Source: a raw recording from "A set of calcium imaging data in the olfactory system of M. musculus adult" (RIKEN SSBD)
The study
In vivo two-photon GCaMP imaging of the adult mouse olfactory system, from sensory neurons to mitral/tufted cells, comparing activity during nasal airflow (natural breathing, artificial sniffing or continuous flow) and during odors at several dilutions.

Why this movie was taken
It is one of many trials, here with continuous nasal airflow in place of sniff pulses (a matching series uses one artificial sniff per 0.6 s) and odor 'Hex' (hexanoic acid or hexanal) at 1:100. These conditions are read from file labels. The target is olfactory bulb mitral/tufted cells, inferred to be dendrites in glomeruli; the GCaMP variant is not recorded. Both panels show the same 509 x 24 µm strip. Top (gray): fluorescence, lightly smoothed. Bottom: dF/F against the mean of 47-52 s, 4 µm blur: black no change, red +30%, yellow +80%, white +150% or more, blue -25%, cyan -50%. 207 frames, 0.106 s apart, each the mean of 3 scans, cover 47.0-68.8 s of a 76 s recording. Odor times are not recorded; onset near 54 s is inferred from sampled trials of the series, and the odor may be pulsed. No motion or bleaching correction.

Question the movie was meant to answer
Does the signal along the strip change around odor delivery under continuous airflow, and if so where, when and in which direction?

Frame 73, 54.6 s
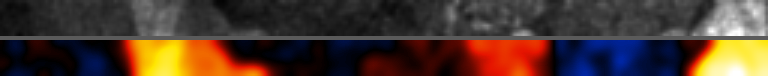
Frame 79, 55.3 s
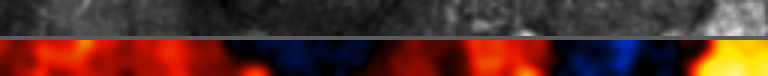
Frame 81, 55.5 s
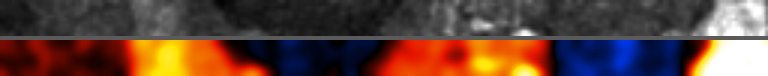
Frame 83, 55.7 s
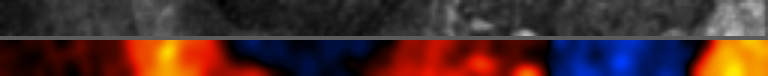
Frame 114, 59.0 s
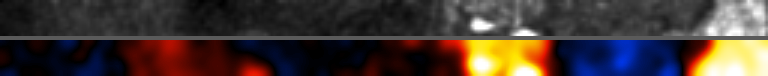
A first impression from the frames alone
Adjoining glomerular zones fire out of step at first, then change strength in opposite directions. Seen: at 54.6 s the third zone is up while its neighbour is barely raised. At 55.0 s the neighbour is near its first peak (about +50%) and the third zone is almost back to baseline, and the kymograph shows a real gap between its first two bursts. Over later cycles the third zone grows to about +75-90% while the neighbour shrinks to about +10%. Known: periglomerular and short-axon cells can inhibit neighbouring glomeruli, and sensory terminals can adapt or facilitate. Inference: the pair may compete, with the growing unit pushing the other down. Separate receptor latencies and independent adaptation could look the same. Opposite drift under one shared odor rhythm excludes a common change in odor concentration as the only cause.

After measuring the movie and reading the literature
Neighbouring odor patches fade and strengthen in opposite directions
During repeated odor pulses, one patch of output-neuron signal in a mouse's olfactory bulb grew over the first few pulses while the patch beside it faded, in 4 of 4 trials of one recording field, but whether one patch influences the other was not tested and trial comparisons gave no sign of it.

Untested first: no sensory input was imaged, and nothing was blocked or silenced, so cause is inference. All counts come from 4 trials of one field, one odor, apparently one animal.

What is seen. About ten odor pulses, 0.6 s apart, drive several zones taken to be mitral/tufted dendrites in glomeruli. In 4 of 4 trials the third zone (T) starts before its neighbour (N), declines while N is rising or high, then grows over later pulses while N fades. In the main movie T's peak goes from +31% to +93% and N's from +49% to about +10%. Every sub-band of each zone agrees.

Two corrections. N lags T throughout, by 147-165 ms early and 116-144 ms late. T's pulsatile amplitude about doubles by pulses 2-3 and then stays flat; later growth of the peak is a rising floor.

Could processing make this? Averaging three scans limits timing to about 0.1 s but cannot reverse a trend. The 47-69 s excerpt and the 47-52 s baseline set the scale, not opposite signs over pulses. Blur could mix signal only near the shared border, and bands away from it agree. Shift is at most 2 um. The strip is 24 um wide, so neighbours outside it are unseen.

Does one zone suppress the other? Competition predicts that a trial with extra N has less T than other trials at the same pulse. After removing what trials share, the N-T correlation is +.17 to +.46. Raw residuals over pulses 2-10 are negative (-.29 to -.57), but mismatched trials are as negative on average, so this is a stereotyped time course. Weak inhibition, or inhibition identical in every trial, remains possible: power is .75 for a one-to-one effect and .27 for half that. L1, more than 190 um from T, also fades, 4/4. In the two periodic trials N is larger and T's second pulse smaller, which favours inhibition, but T's first burst lasts longer, which does not; airflow is confounded.

A broader version stays open at about 10%. L1-T residuals are negative in 4/4 trials in pulses 4-10, but L1-N is as negative and the result fails for pulses 2-10.

The first reader's exclusion of concentration as a sole cause is too strong, since some glomeruli respond less at higher concentration (PMC11908152).

The ordinary reading, about 70%, is separate latencies and separate adaptation or facilitation. Moran et al. (PMC8059884) show both in glutamate input, with a facilitating example for hexanoic acid, closely matching calcium. What remains new is one repeatable adjoining pair. The probable source, Iwata et al. 2017, could not be read and may plot it.

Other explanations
1) N inhibits T (about 8%). For: T falls as N rises in cycle 1, 4/4; in the 2 periodic trials N is larger (cycle-1 mean .44, .36 against .30, .25) and T's second pulse smaller (fundamental .13, .13 against .26, .19). Against: in those trials T's first burst lasts longer, 5 frames above half peak against 3 and 4; trial-specific N-T correlation is not negative; airflow mode is confounded with N, 2 against 2.
2) T pushes N down (about 3%). For: opposite trend. Against: L1 fades too, although neighbours outside the 24 um strip are unseen; no trial-specific N-T opposition.
3) Broad early inhibition of T by several strongly driven zones, relaxing as they adapt (about 12%). For: T is cut off while L1, N and R are high or rising; L1-T residuals are negative in 4/4 trials in cycles 4-10 (-.67 -.29 -.84 -.93) and trial-specific r is -.39 to -.50 there. Against: L1-N is as negative (-.54, -.55); over cycles 2-10 the trial-specific L1-T value is -.04 to +.27 and mismatched trials are equally negative; pulsatile amplitude gives -.21 to +.31; several pairs were tested uncorrected; R-T is not negative in cycles 4-10.
4) A shared concentration change acting through opposite (non-monotonic) concentration responses. Not excluded, contrary to the first reader's wording: some mitral/tufted glomeruli respond less at higher concentration (PMC11908152). R's steady pulses argue mildly against a large change. About 4%.
5) Artefact (about 3%). See the processing paragraph in the full report.
6) Indicator summation alone: plausible for T's rising floor after cycle 3, insufficient for the doubled pulse amplitude.

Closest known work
NEAREST, opened: PMC8059884 (Moran et al. 2021; passages). Same: mouse bulb glomeruli show facilitating, adapting and suppressive responses over successive inhalations, different between glomeruli for one odorant, with glomerulus-specific latencies; a slow facilitating rise is illustrated with hexanoic acid. Differs: glutamate plus red calcium sensor; mostly artificial inhalations or natural breathing, not apparent odor pulses in continuous flow; no adjoining opposed pair in the passages read. LEFT AS NEW: only this one pair with opposite drifts and a persistent 0.12-0.16 s lag, repeating 4/4 in both airflow modes.
PMC8578712 (passages opened): blocking postsynaptic excitation reduces adaptation for many pairs and leaves distinct patterns; pharmacology on glutamate signals.
PMC11908152 (passages opened): interglomerular inhibition and non-monotonic concentration responses in mitral/tufted glomeruli; not pulse-by-pulse change.
PMC6597857 (passages opened): inhalation-linked timing by cell type, at slow inhalation to limit adaptation.
PMC3610170, PMC4672005 (abstracts only): mitral/tufted temporal dynamics and adaptation.

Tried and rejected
Grey-panel dF/F gave much larger percentages than the colour panel, probably from display offset; replaced by decoded colour. Fixed windows around R peaks picked up the previous cycle in some cells (-0.42 s); replaced by Fourier and least-squares phase. My first residual test used cycles 4-10 only and read as nil for N-T; cycles 2-10 gave a negative value, which mismatched-trial pairing showed to be a shared time course. A known injected effect is detected at gain 1 with power .75 but not reliably at 0.5. L1-T and L1-N negatives in cycles 4-10 are left unresolved. Exponential time constants overlap between zones and do not single out the pair. Searches for the source paper found nothing readable.

